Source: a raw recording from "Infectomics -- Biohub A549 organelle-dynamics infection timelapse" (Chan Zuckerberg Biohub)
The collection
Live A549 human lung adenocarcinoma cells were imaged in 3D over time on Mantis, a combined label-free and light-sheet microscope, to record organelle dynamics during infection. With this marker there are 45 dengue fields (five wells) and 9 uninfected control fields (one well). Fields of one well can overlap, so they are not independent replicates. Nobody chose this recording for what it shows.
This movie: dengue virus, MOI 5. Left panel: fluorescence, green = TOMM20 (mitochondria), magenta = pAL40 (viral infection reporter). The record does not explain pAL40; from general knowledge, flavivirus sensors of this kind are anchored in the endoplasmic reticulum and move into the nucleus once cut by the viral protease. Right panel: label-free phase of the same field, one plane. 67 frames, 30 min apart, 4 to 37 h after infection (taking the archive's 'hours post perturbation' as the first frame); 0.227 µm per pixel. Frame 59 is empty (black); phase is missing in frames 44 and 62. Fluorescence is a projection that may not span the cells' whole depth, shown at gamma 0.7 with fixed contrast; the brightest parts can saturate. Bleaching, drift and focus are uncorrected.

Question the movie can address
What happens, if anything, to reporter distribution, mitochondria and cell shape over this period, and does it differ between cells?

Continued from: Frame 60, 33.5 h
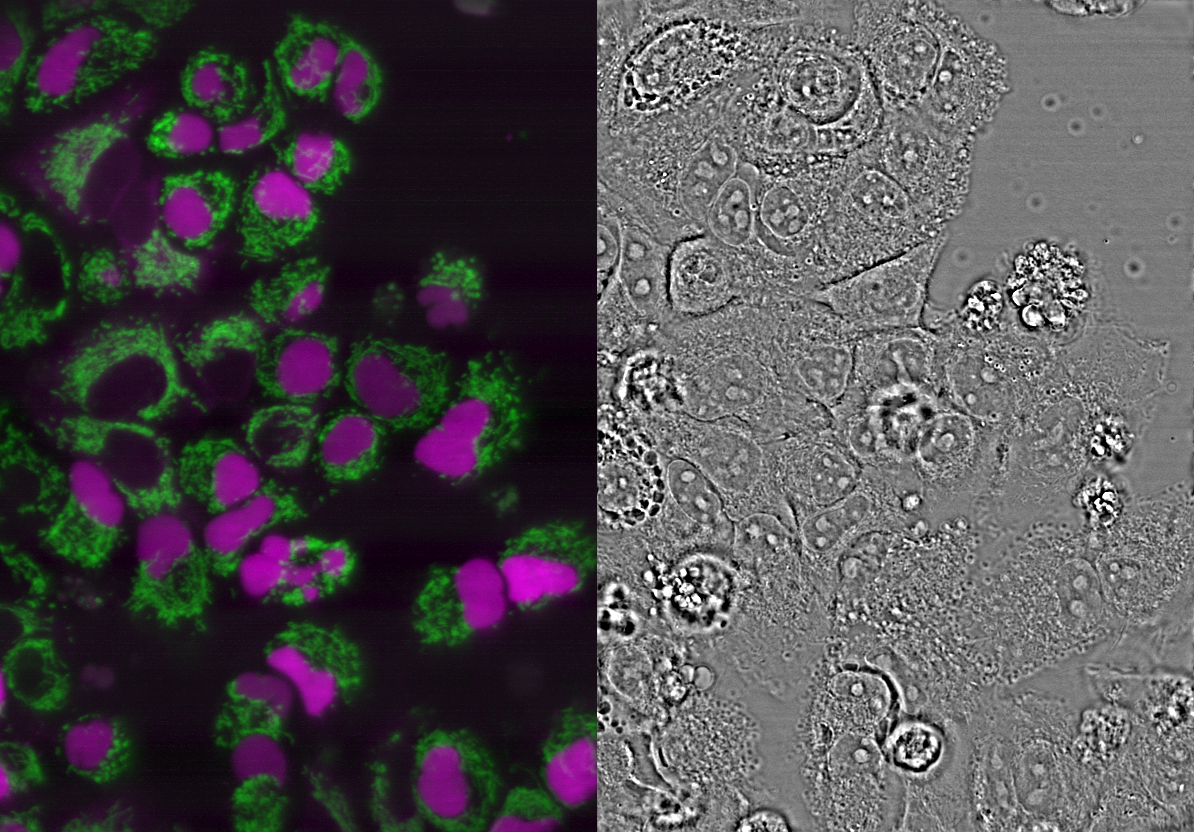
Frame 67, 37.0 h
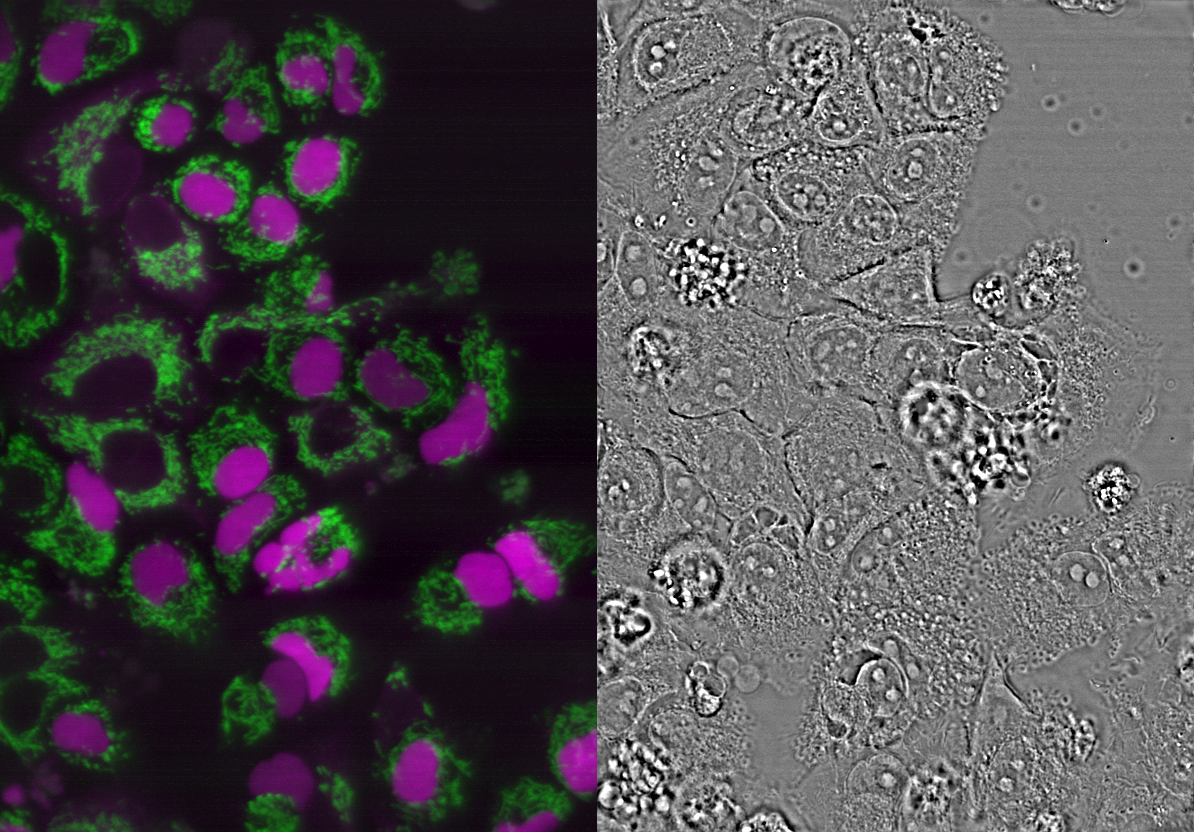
Death continues to the last frame, yet neighbouring responders survive. Beside the central cells, an oval responder is intact at 34.5 h; by 35.0 h its reporter is a small remnant, its TOMM20 is clumped and phase shows blebs. The upper-cluster cell that never flattened swells into a dome at 35.0 h, loses its nuclear fill by 35.5 h and is blebbing by 36.0 h. The bridging pair's slow sibling, thick-edged and with only a small nuclear signal, collapses by 36.5 h. Retraction can therefore precede death, although the large beaded outer cell flattens again, so it remains reversible. The newest free-edge corpse loses its reporter by 34.0 h, probably through membrane leakage.

A dark-nucleus central cell instead draws its mitochondria into a long, thin strand toward the free edge, probably along microtubules in a new protrusion. Central dark nuclei stay dark, and the granular responder keeps its lobed fill.

Most survivors retain threaded mitochondria, so visible fragmentation is not a general early consequence of reporter activation. Uninfected fields followed to the same hour show no nuclear filling and only scattered debris, so the deaths here probably relate to infection; no caspase or viral antigen is imaged, so no single death, or misshapen nucleus, can be assigned to dengue.

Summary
Dengue makes its NS2B-NS3 protease at the ER; if pAL40 works like similar sensors, cutting frees it to enter the nucleus. At 4 to 5 h the reporter is mainly cytoplasmic, with some dim nuclear signal that uninfected cells also show. Nuclei begin filling at about 8 h, as a comparable sensor did in dengue-infected U2OS cells (PMC9640912), and by 13.5 h many across the islands are filled, while others stay dark or hazy.

Responders keep dividing, with a burst around 14.5 h. Their nuclear fill disperses as mitosis begins and returns within about an hour of division, probably by re-import of reporter already cut. Mitochondria scatter in mitosis, then regather into threaded networks.

From 17 to 18.5 h some responders' nuclei leak reporter. Three free-edge daughters die by 18.5 h as blebbed, apoptosis-like bodies. Deaths recur at about 23 h and become more frequent from about 26 h to the end, as clear mitoses become rare. Some nuclei grow lobed and change shape repeatedly. At 37 h many responders survive beside debris, and several dark-nucleus cells remain.

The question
Partly answered. The reporter clearly moves from cytoplasm to nucleus in many cells, with timing and extent differing between cells: smooth nuclear fills cover about 2 to 3% of the field until 8.5 h and about 13% by 19 to 25 h. A field from a second infected well shows the same rise, and two uninfected fields, both from one well, show none, so the shift is very probably infection-dependent. Dark nuclei may reflect no infection, late infection or low expression; the hazy pair at 24.0 h, with nuclei dimmer than their visible cytoplasmic reporter, is better evidence of little cleavage. Mitochondria change position and reorganise in mitosis, but most living cells keep threaded networks to 37.0 h; collapse accompanies death. Overall TOMM20 dims by about 40 to 45% here and in an uninfected field alike, so that is not an infection effect. Shape changes include rounding, reversible retraction, nuclear lobing and blebbing death (18.5, 24.0, 37.0 h). Blebbing deaths are far rarer in the uninfected fields, which supports but does not prove a role for infection; there is no independent infection or death marker.

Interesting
1. Mitosis may reveal the reporter's cleavage state. Most responders' daughters refill their nuclei, to five to six times the cytoplasmic level at 22.0 h, but the hazy pair born at 21.0 h stays near or below its cytoplasm. Cut reporter is probably soluble and uncut reporter ER-bound; I am moderately confident. Test with a cleavage-site mutant, a protease inhibitor and blots of cut reporter.

2. Nuclei deform and sometimes leak soon after division. One free-edge daughter lost reporter at 17.0 h, refilled by 17.5 h and was dying by 18.0 h; the granular responder leaked at 18.0 h, refilled and survived with a lobed nucleus to 37.0 h. It and the deeply cleft nucleus near the free edge are sisters from one mitosis at 14.5 to 15 h. Uninfected fibroblast nuclei also bleb within about 12 h of mitosis and then rupture (PMC13761373), so the division itself may be the trigger. Deformation is clear; rupture and repair are probable, a viral cause unproven. Test with a nuclear-import reporter, lamin and cGAS or BAF imaging, in infected and mock cells.

3. Death may run in lineages: all four daughters of the two free-edge mitoses died, three by 18.5 h and the last by 33.5 h, while both daughters of the oval cell that divided beside them survived. A faint-reporter cell died by 30.5 h, so strong reporter is not required. Inherited stress or faulty division could contribute; confidence is low from so few cells. Test by tracking lineages in infected and mock fields with caspase and viral-antigen markers, varying light dose.

